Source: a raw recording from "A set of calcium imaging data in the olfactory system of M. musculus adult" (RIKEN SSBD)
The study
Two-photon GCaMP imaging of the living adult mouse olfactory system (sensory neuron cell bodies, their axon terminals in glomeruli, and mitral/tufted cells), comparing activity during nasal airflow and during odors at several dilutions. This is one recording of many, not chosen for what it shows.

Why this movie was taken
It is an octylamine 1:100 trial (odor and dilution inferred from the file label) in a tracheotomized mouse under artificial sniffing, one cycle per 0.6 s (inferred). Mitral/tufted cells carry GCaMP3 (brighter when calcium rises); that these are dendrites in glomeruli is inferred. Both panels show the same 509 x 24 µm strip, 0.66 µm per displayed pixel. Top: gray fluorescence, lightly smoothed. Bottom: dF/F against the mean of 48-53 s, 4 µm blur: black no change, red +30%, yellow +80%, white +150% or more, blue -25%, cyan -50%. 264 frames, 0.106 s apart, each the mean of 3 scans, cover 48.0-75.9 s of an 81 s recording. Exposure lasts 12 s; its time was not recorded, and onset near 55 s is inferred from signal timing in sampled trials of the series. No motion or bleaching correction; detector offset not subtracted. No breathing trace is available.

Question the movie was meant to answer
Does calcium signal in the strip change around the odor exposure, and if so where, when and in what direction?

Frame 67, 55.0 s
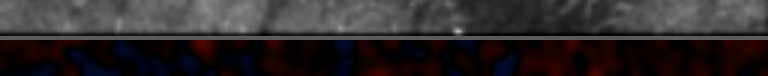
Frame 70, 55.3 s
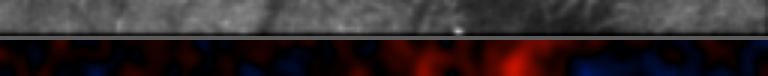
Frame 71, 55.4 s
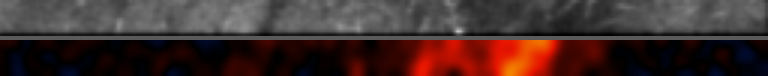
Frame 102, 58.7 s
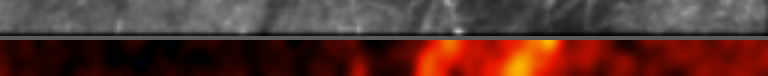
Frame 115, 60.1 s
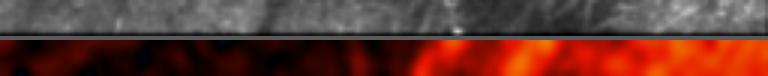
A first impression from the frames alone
An airflow-following territory pauses its sniff pulses when its neighbour is first excited. Seen: this territory pulses by a few percent per 0.6 s before odor. At 55.3 s a broad, slightly low patch appears there as the early territory first rises; it then stays flat with faint pulses for about 1 s before climbing. My notes record the pause in all four trials. Inference: fast lateral inhibition through periglomerular or short-axon cells could suppress the airflow-driven input just before the territory is excited. The mean does not fall clearly below the sniff-rate swing, so inhibition is not established.

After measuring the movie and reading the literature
A sniff pulse goes missing at odor onset
A patch of one mouse olfactory bulb strip that brightens slightly with every puff of air misses at least one pulse just as its neighbour first responds to an odor, in four of four trials; why it does so cannot be told from these films.

What these films cannot test comes first: there is no blank valve trial, airflow trace, sensory-axon recording or receptor block, and the probable source paper could not be opened. The cause of the pause is therefore inference. The count is four trials of one odor in one strip.

The right-hand territory follows airflow. Before odor its fluorescence swings at 1.67 Hz, the rate of the artificial sniff, by about 2% either side of the mean in four of four trials; the left of the strip hardly does so. The swing is not tissue movement.

When the neighbouring early territory begins its jump of about 50%, at 55.3 s in the main movie, the next pulse of the airflow follower is missing. Scored against each trial's own pulse shape, the onset cycle is the weakest of its trial in four of four; none of 44 pre-odor cycles is as low. In two trials pulses begin to return at the next cycle; in two they stay absent for up to three, where the rising baseline limits the measure. The first reader's pause of about a second is thus right on average. The 'low patch' lies within the normal swing, and the raw signal does not sink below its trough.

Several measurements weaken this. The main movie alone is the least convincing: about one in ten pre-odor windows is as quiet. A plain spread measure over 1.2 s does not fall clearly. If the small rise seen across the strip is subtracted as common light, the gap becomes ordinary in the main movie and shallower elsewhere. Quiet spells of similar depth also appear later in every trial. Averaging three scans per frame acts alike before and after onset and cannot remove a pulse by itself.

The timing suits inhibition from the early territory, which turns on about 0.3 s before the missing peak was due, and a recent study reports late-activated glomerular output suppressed by earlier glomeruli. But paired imaging found suppressed output nearly always tied to lost input, so octylamine may instead quiet the receptor neurons. Valve switching may weaken the airflow; a second step in the early territory one sniff later, in four of four trials, argues against a full stop of flow, not a weaker one.

The pause is repeatable here and of a kind expected from known suppression at odor onset. What remains new is a missing pulse of an airflow-following glomerular territory, not found in print. Blank valve trials and axon imaging would decide.

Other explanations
(1) Lost sensory input, about 25% (part of the 60% above): octylamine briefly quiets the receptor neurons of this territory. FOR: a check. AGAINST: the same territory is strongly excited seconds later. Untested.
(2) Valve switching changes flow for a cycle, about 20%. FOR: no airflow trace or blank; one pulse only in 2/4 trials. AGAINST: odor drives early to +45-57% in that cycle and a second step follows in 4/4; up to three pulses missing in 2/4. A weaker flow is not excluded.
(3) Fill-in or phase cancellation, about 15%: a small broad positive signal (+2-6% in left and mid) or a phase shift of the pulse (-31 to -57 degrees after onset) masks it. FOR: left subtraction removes the gap in trial 19 and weakens it in the others. AGAINST: half-subtraction leaves 1/44 cycles as low.
(4) Chance or motion, about 5%: 0/44 cycles as low; shifts do not follow the rhythm.

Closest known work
Nearest opened: PMC12236928 (passages): mitral/tufted cells linked to late-activated glomeruli are mostly inhibited early in odor delivery; responsiveness to light drive falls about 30 ms after competing activity and stays low over 180 ms. Same: earlier glomeruli suppress later ones. Differs: it probes odor- or light-driven input. Left as new: a pre-existing sniff-locked pulse missing at odor onset in a glomerular territory, cause untested.
PMC8059884 (passages): suppressive and biphasic responses; suppression nearly always in glutamate input; little evidence for lateral inhibition. Supports the input rival.
PMC7378796 (passages): sniff-locking, and inhalation-linked hyperpolarization in putative tufted cells during odor. Differs: single cells.
PMC3610170 (passages): M/T calcium dynamics; no missed pulse in those passages.
PMC7335155 (passages): antagonism in sensory neurons; bears only on the input rival.
PMC5179112, PMC6367436, PMC6597857, PMC8578712: not opened; abstracts in checks.

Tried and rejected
Motion or focus as source of the rhythm: rejected. Global dimming: rejected. Dip below trough: not found in the raw late signal; left open after left subtraction. Gap at odor offset as a valve test: quiet spells fall at 61.8-71.3 s, not at one common time, so undecided. A second airflow follower without odor excitation: none strong enough in the strip. My earlier statement that the gap is about one pulse in general: withdrawn, true in 2/4 trials. A print report of a missed airflow pulse at odor onset: not found.

